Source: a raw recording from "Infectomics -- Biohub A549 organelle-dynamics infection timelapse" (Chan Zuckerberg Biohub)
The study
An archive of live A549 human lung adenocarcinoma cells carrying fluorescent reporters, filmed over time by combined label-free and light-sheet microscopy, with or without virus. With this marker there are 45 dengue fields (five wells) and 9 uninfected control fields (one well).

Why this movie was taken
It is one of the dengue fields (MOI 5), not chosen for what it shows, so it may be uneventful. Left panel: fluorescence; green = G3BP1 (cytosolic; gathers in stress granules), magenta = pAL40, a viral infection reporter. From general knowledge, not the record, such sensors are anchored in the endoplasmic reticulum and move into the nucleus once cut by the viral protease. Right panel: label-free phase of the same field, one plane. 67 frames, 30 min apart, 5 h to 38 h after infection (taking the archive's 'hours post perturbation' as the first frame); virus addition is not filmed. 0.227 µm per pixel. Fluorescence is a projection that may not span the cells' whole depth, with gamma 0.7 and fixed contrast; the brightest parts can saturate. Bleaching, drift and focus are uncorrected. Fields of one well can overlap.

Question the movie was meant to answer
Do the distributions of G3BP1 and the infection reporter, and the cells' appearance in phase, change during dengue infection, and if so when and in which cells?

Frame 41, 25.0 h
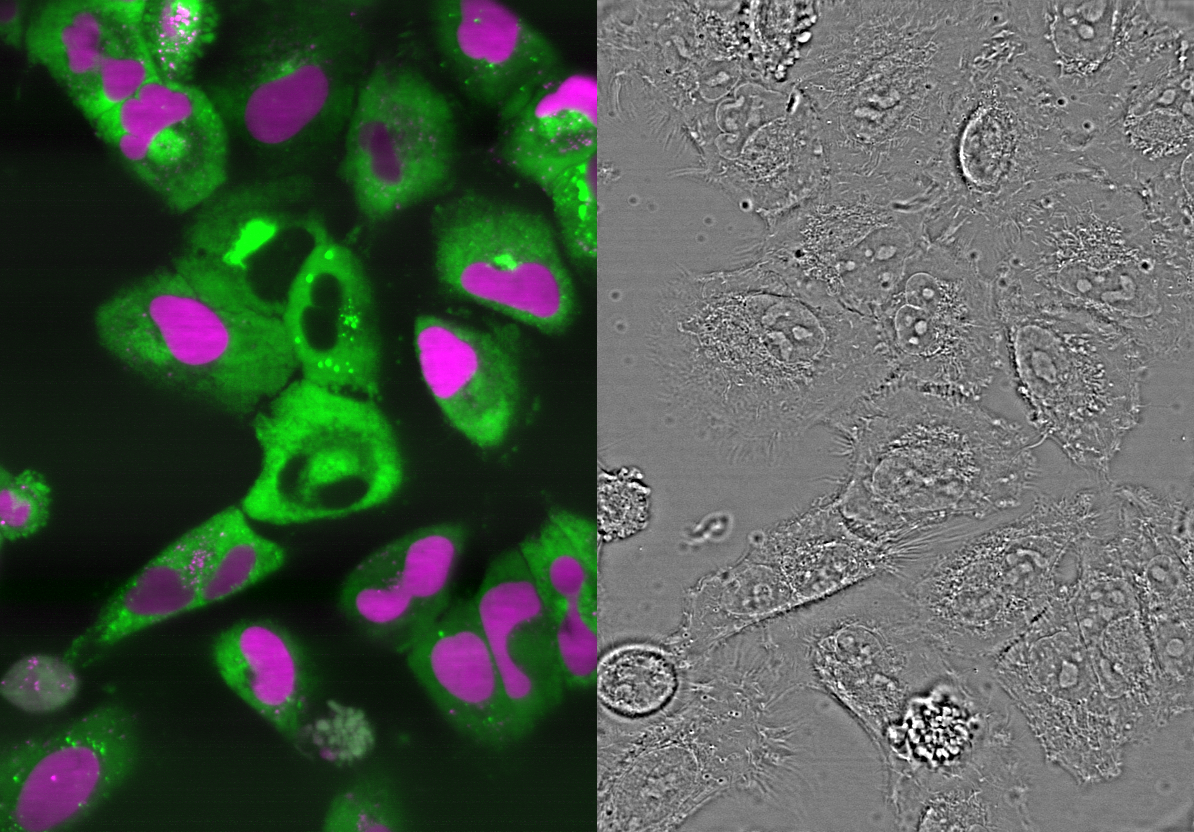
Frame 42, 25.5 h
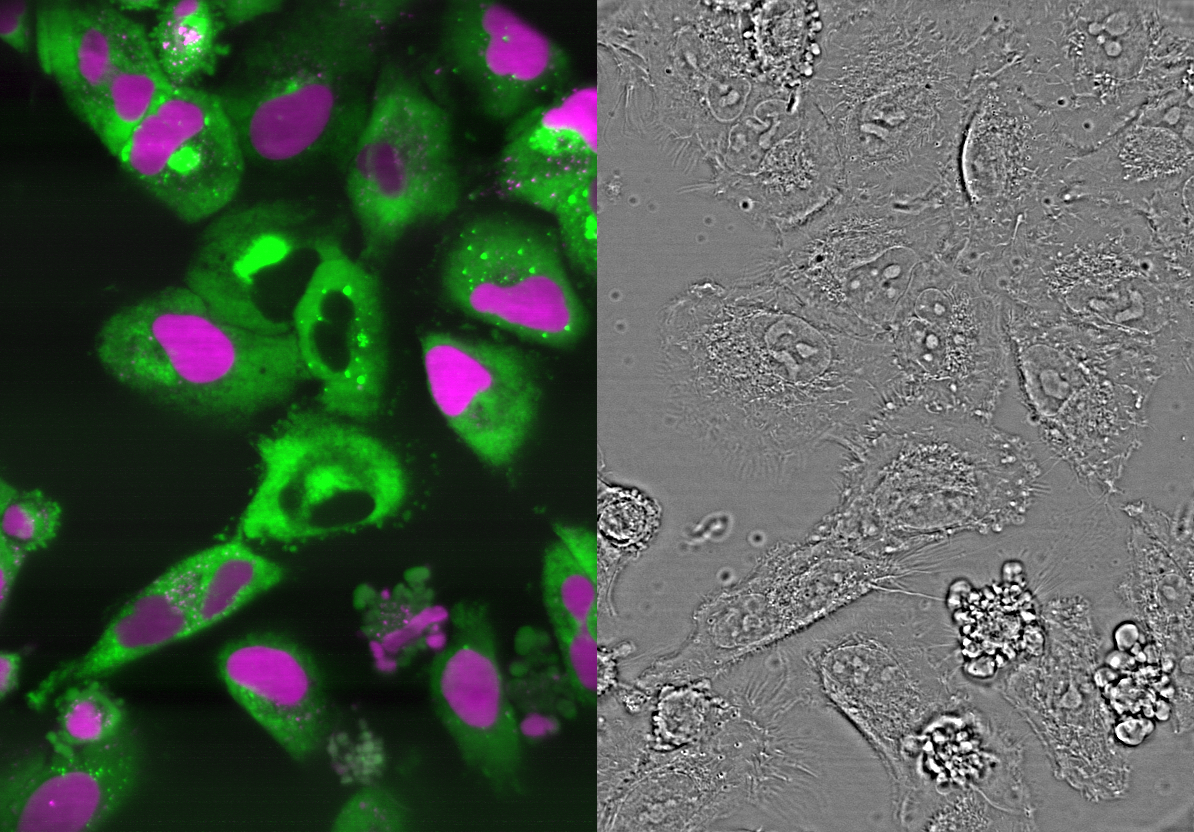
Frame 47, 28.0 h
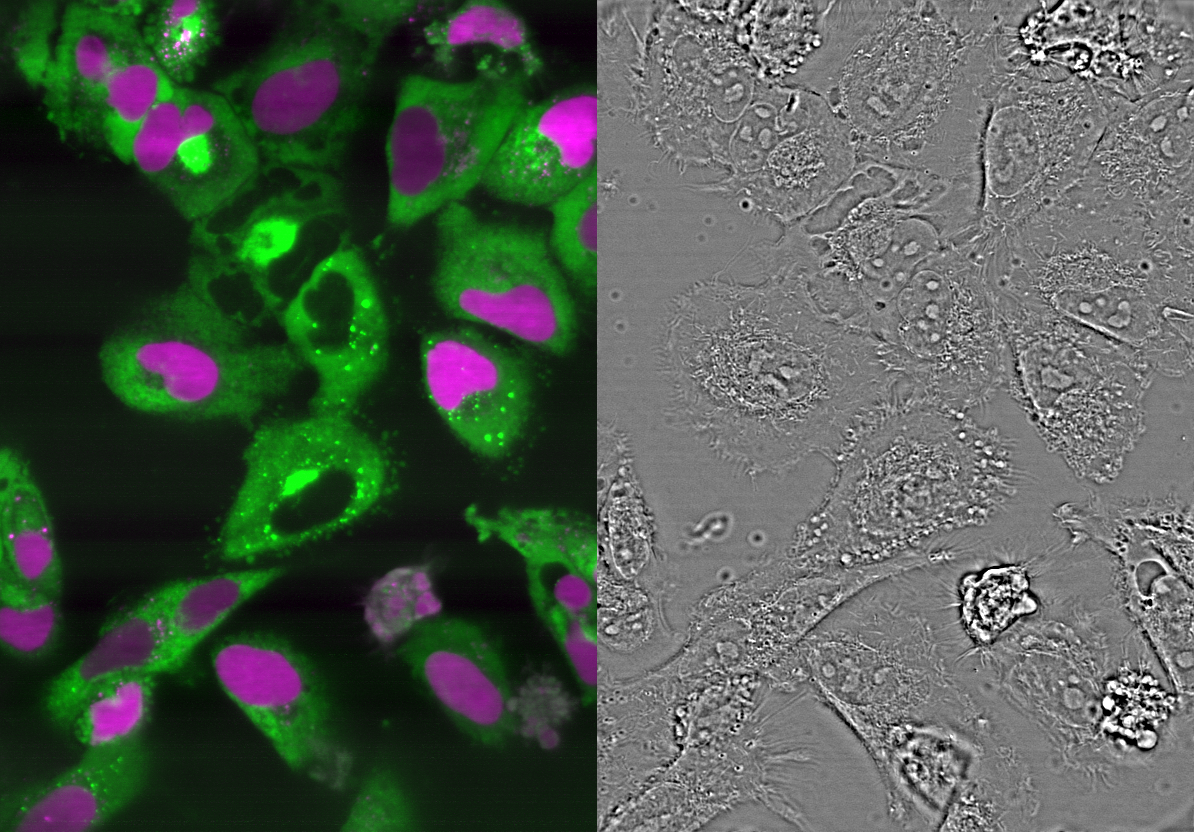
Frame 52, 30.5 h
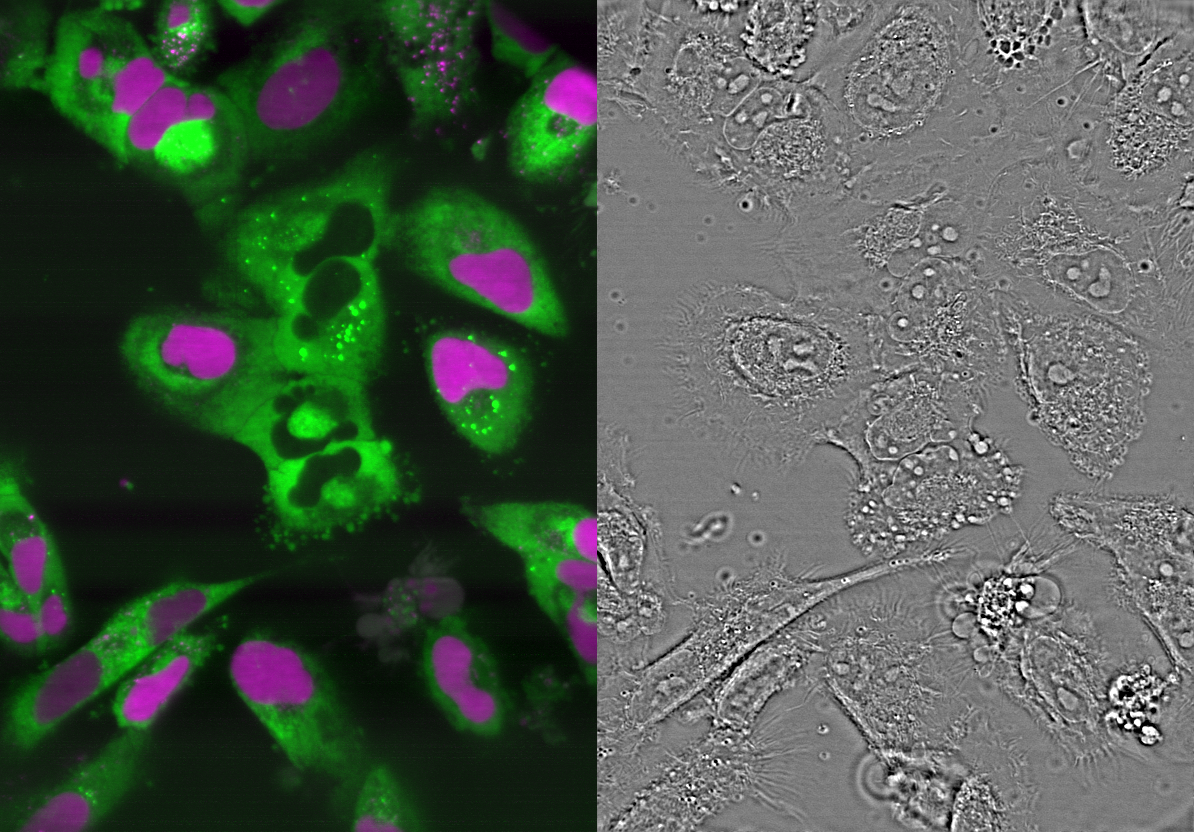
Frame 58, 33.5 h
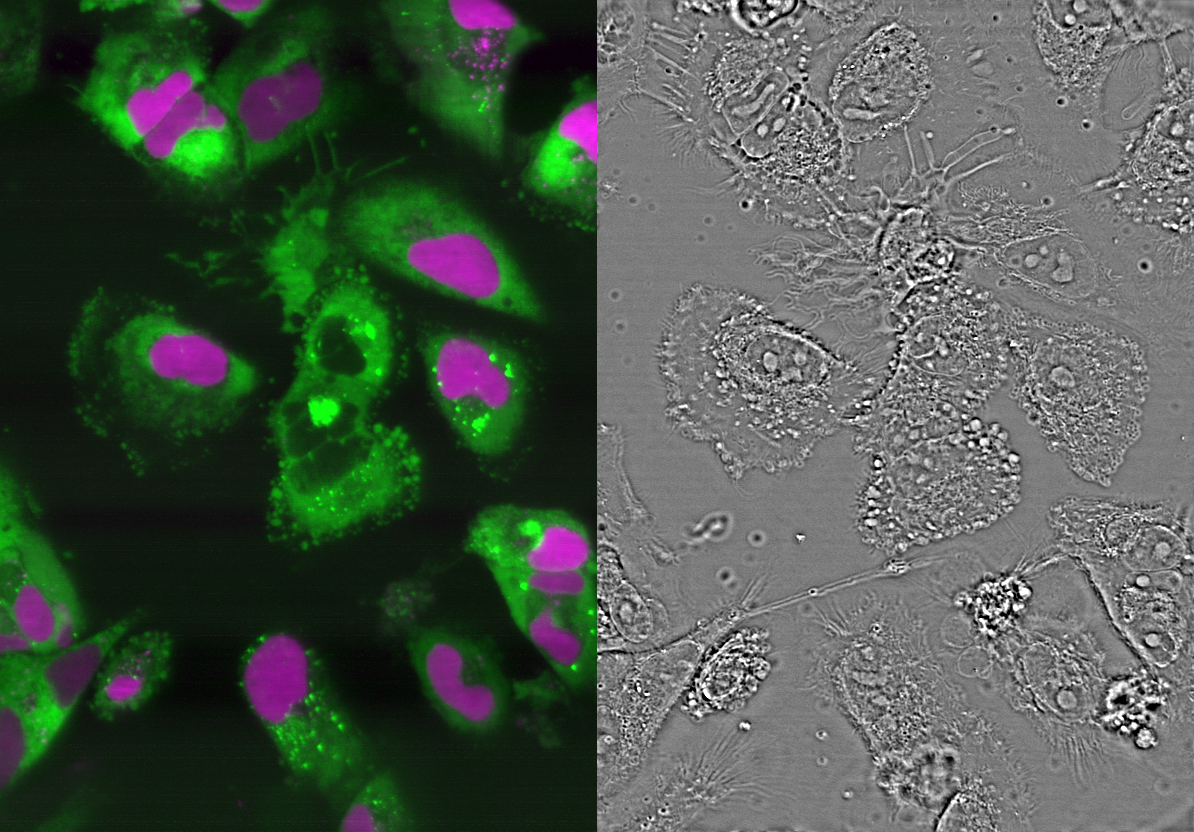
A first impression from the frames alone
Perinuclear vacuolation appears and resolves within about two hours without death. The cell's nucleus carries a bite-like notch at 27.5-28 h. Phase then shows a sponge of round vacuoles around the nucleus at 29.5-30 h, which has cleared by 30.5-31 h, after which the cell spreads widely and survives to 38 h. Fast loss is easier to reconcile with fusing, shrinking or secreted endosomal compartments than with terminal paraptotic ER swelling, but neither is shown. A recoverable vacuolar episode is not the usual picture of cytopathic vacuolation.

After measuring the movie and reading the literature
Bubble foam comes and goes in dengue-infected cultures
From about a day after dengue virus was added, single lung cells filled the region around the nucleus with fluid-like bubbles; in 18 such cells the bubbles vanished again, usually within 2 to 5 hours and in 17 without the cell visibly dying at once, while two uninfected fields from one well showed no such foam.

The vacuolation episode is real. In the chosen cell a ring of phase-dark bubbles about 1-1.6 um wide starts at 28.5 h, is full at 29-30 h and is gone at 30.5 h. Phase shows a single plane, so bubbles might have moved out of it, but the same places are holes in the projected G3BP1 cytosol and fill in again; three B3 cells behave alike. The projection may not span the whole cell, so small bubbles elsewhere are not excluded. The cell is attached at 38 h. The nuclear notch was there by 26 h and outlasts the bubbles.

The stronger result is that this cell is one of many. Eighteen foaming cells cleared in four dengue fields from four wells, 17 of them still attached; one was followed within about 1.5 h by a rounded refractile cell. At least five others had not cleared when viewing ended. In the clearest cases bubbles enlarge, merge into lumina against the nuclear envelope and flatten within one or two frames. These counts are by eye and unblinded, and later survival was not scored for each cell, so lasting recovery is shown for some and not as a rule.

An automatic score passed its threshold in 4, 13, 11 and 15 of 26 late frames in the dengue fields and in none of 134 control frames. Three points go against leaning on it: the threshold was set after the fact, the target itself peaks at 8 against a control maximum of 7, and two passing dengue frames were not confirmed as foam. Control fields show edge blebs but no foam by eye. They are one well, so 4 of 4 wells against 0 of 1 cannot prove that the virus is the cause. Several onsets cluster near 28.5-29.5 h in different wells, which a shared disturbance could explain; others are spread over ten hours.

The bubbles' identity is untested. Lumina along the nucleus lean toward dilated endoplasmic reticulum, but the reporter does not outline them and enlarged endosomes remain nearly as likely. One foaming cell has a reporter-dark nucleus, so infection of each foaming cell is not shown.

The record is silent. The nearest opened papers are BK polyomavirus, with reversible endo-lysosomal vacuoles, and Zika in myoblasts, with vacuolation read as paraptosis-like. What is left as new is repeated clearing in dengue-exposed A549 cells. Monel 2017, the likeliest place for a comparison, was not opened. Deciding tests: an ER-lumen marker with fluid-phase dextran at minute intervals, more uninfected wells, and blinded survival of foaming versus other cells.

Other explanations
1. Enlarged endosomes/macropinosomes, about 40%. For: round fluid-like vacuoles, some tiny ones peripheral, BKPyV precedent. Against: perinuclear packing and lumina along the nucleus. The ER-type reporter does not outline the vacuoles, which counts against ER or merely reflects a cleaved reporter.
2. Focus, projection or splice artefact, <3%: one cell at a time, several frames, and matching G3BP1 holes in the 4 cells checked (target, three in B3).
3. Ordinary A549 behaviour or light/reporter stress, about 10%: not seen in two control fields, but one well, and a short episode could fall between the 16 control frames per movie viewed by eye; the score covers all frames but is barely sensitive to a target-sized episode.
4. Osmotic, temperature or medium event in the infected wells, about 10%: several onsets cluster near f48-50 in different wells, which is for it; others spread from f44 to f64 and neighbours differ, which is against.
5. Products of dying neighbours rather than the cell's own infection, about 15-20%: a B3 cell with a reporter-dark nucleus also foams; it may lack infection or only the reporter.
6. Terminal paraptosis only: contradicted as a rule by the cleared, attached cells, but not excluded for the unresolved ones.
7. Lipid droplets: unlikely, phase-dark rather than bright.
(1 concerns identity; 2-5 concern cause.)

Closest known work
Nearest opened: PMC11581322, BK polyomavirus in kidney cells: transient vacuoles followed live, most early ones gone before 36 h without apparent harm, a late wave next to lysed cells; endo-/lysosomal. Same: virus-induced, reversible. Differs: DNA virus, driven by massive uptake, cell type, many hours.
PMC7508361 (opened), Zika in human myoblasts: strong vacuolation called paraptosis-like; cites Monel 2017 (PMC5470047, NOT opened). Same: flavivirus and vacuoles. Differs: Zika, cell type, read as death; no reversal in the passages read.
PMC9555206 (opening only): Zika vacuoles in neural progenitors as a paraptosis signature.
PMC8121593 (opening only): dengue exposure vacuolates blood monocytes; TNF-alpha linked.
PMC5342458 (opening only): review of vacuolization in death and survival.
Left as new: repeated clearing in single dengue-exposed A549 cells.

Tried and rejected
First dark-spot detector did not separate foam from edge blebs: a control reached 38, above the target's 28, and viewing the control hits showed blebs. It was replaced by enclosed dark holes with a bright rim; the >=9 threshold was chosen after seeing the scores. The target itself never reaches it (maximum 8; control maximum 7). One early B3 frame (f33, score 9) and one B2 hit (f60, near the granular reporter-poor cluster) pass and were not confirmed as foam; not every passing late frame was viewed. Consecutive frames are not independent. Reporter on vacuole rims: none clear. Link to the nuclear notch rejected on timing. Not done: blinded counts, frequency per cell, other planes, survival of foaming versus non-foaming cells, remaining fields.

